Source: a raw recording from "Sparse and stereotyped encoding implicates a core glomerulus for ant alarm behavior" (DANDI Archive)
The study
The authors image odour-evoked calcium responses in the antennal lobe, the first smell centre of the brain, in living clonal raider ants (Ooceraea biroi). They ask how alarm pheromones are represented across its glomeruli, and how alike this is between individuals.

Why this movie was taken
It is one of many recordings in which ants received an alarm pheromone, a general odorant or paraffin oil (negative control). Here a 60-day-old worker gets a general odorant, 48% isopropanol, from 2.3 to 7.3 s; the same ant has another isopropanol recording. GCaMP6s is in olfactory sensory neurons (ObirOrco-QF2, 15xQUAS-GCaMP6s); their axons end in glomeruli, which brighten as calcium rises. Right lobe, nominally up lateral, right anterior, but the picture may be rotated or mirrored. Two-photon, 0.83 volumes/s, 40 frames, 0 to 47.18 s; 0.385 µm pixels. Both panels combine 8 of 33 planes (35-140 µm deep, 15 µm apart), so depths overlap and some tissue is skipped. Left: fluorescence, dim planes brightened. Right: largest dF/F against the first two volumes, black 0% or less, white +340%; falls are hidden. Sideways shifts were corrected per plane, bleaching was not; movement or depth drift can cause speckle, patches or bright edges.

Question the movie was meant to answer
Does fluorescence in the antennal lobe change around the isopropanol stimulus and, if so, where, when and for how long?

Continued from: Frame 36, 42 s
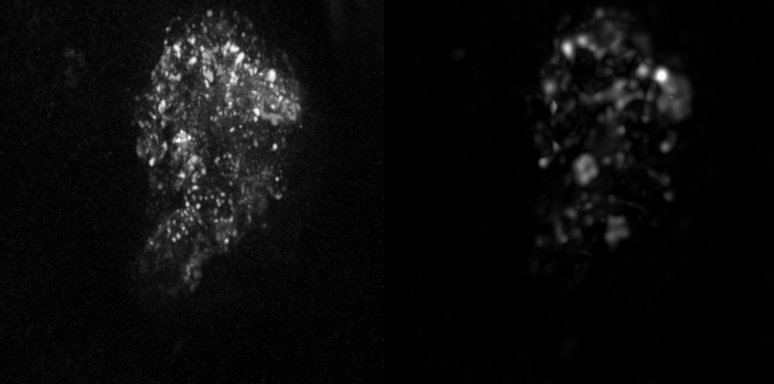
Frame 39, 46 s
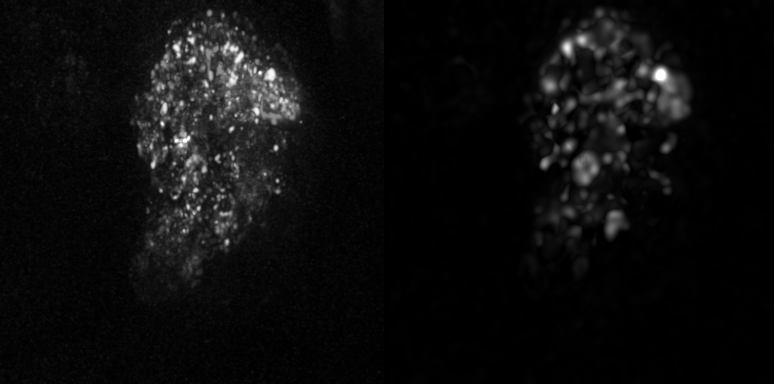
The antennal lobe most likely slips back into its displaced depth by 44 s and stays there through 46 s, so this return of dF/F, almost 40 s after the isopropanol ended, is poor evidence for new sensory neuron firing. The bright cluster's patch and many small posterior spots reappear as that cluster becomes compact, while the ringed glomerulus at the posterior edge and the far-medial outlines blur. The anterior-edge punctum and its broad patch barely change, as expected if the tissue had only partly left this depth at 42 s.

The central glomerulus enlarges slightly around a dim core, and the medial-anterior patch brightens and changes shape; both then hold nearly steady. That plateau fits terminal-rich neuropil resting in the sampled planes, though sustained calcium cannot be excluded.

So far, these sites have brightened repeatedly without odour and nearly vanished near the baseline depth, so none of them needs an isopropanol response to explain it. Only the medial rim of the posterior lateral ring rose steadily during the pulse and declined afterwards; it now shows just the modest signal, about 30 to 45%, that this depth gives without odour.

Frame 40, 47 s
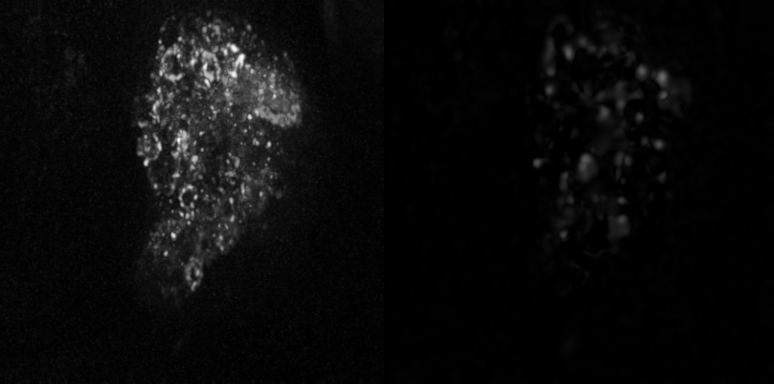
The antennal lobe most likely moves most of the way back toward its original depth within one volume, about 40 s after the isopropanol ended, so this sharp loss of dF/F is unlikely to be sensory axon terminals clearing calcium. The lateral glomerular rims and the posterior-edge and far-medial rings regain their outlines together as the anterior-edge punctum and its patch dim. The small ring medial to the central glomerulus also returns, marking the intermediate depth seen at 24, 27 and 39 s.

The central glomerulus again shrinks to a dimmer patch with a filled core, and the medial-anterior one leaves a faint block; slow GCaMP6s decay would not redraw their surroundings.

Across the movie, most fluorescence changes follow tissue depth. When volumes with similar anatomy are compared, the central glomerulus is no brighter around the pulse than long after it. The medial rim of the posterior lateral ring does differ: its dF/F was about 70% at 6 s, but only 3% now and 8% at 39 s in similar views. A weak response in that glomerulus's sensory axon terminals is therefore the best remaining candidate, although imperfect matching of depth could still contribute.

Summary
In this worker's right antennal lobe, olfactory sensory neuron axons end in glomeruli, and GCaMP6s reports calcium in those axons, not the lobe's output. At rest, several glomeruli appear as rims with dim cores, as expected if terminals concentrate peripherally. From about 2.4 s, as isopropanol began, dF/F patches appeared while the resting anatomy also changed. A central patch flickered between about 30 and 80% during the pulse, and a broad jump followed in the volume starting near 7.3 s. On the medial rim of the more posterior lateral ringed glomerulus, dF/F instead climbed steadily from 4 to 7 s and faded slowly afterwards.

The lobe probably moved repeatedly between near-baseline, intermediate and displaced depths. The displaced pattern was reached at 7 s and held at 13-17, 21-23, 29-31 and 34-35 s, then returned at 38, 40-41 and 44-46 s, with partial returns at 33 and 42 s. Each time, lateral glomerular rims blurred while the same patches brightened. Near-baseline anatomy at 25 and 36 s left little dF/F. Slow GCaMP6s decay would not redraw anatomy this way, so most changes probably reflect movement.

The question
The movie answers partly. Fluorescence does change around the stimulus, but most sites brighten again without odour whenever the tissue returns to the same position. The 27 s volume closely repeats the anatomy of 2-6 s and reproduces the central patch, so the central glomerulus is not a convincing responder.

The best candidate is the medial rim of the posterior lateral ring. Compared with later volumes of similar anatomy, and allowing for bleaching, it shows no clear excess at 2-4 s. It is about 17 percentage points higher at 5 s, 25 to 45 points higher from 6 to 12 s, and no different by about 16 s; the usual scatter is about 6 points. Nearby lateral spots were also brighter at 5-6 s than at 27 s, by more than twofold. This rise during the odour and slow fall afterwards fit calcium in the terminals of one receptor class, but depth matching is imperfect, so my confidence is moderate at best. Lateral rings also brighten during the odour in this ant's other isopropanol recording, though that one moves even more. A weak, sparse response would suit her age: in other clonal raider ants, 48% isopropanol drove broad responses at 15-20 days, whereas the mean peak was more than 57-fold lower at about 60 days (PMC11265976). Weak responses elsewhere, and decreases, could be hidden.

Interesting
1. The lobe switches abruptly between recurring depths and stays there for one to several volumes. Head muscle or gut movements might drive this, and the first shift near pulse onset could be a reaction to odour or airflow. I am fairly confident of the movement, but not its cause. Filming the ant during isopropanol, paraffin oil and no-stimulus trials, with a calcium-insensitive red marker, would test it and would also test the lateral ring's response.

2. Some glomeruli are crisp rings at 0 s, whereas the anterior-medial one is more diffuse. Receptor classes might differ in how their axons fill a glomerulus, though optical sectioning could also explain this; my confidence is moderate. Dense stacks with synaptic and projection neuron labels would test it.

3. Very bright puncta cluster lateral and posterior to the central glomerulus. They could be axonal swellings, indicator aggregates or age-related autofluorescent granules in this 60-day-old worker. I am unsure which. Spectral imaging in young and old ants, with and without GCaMP6s, would distinguish them.

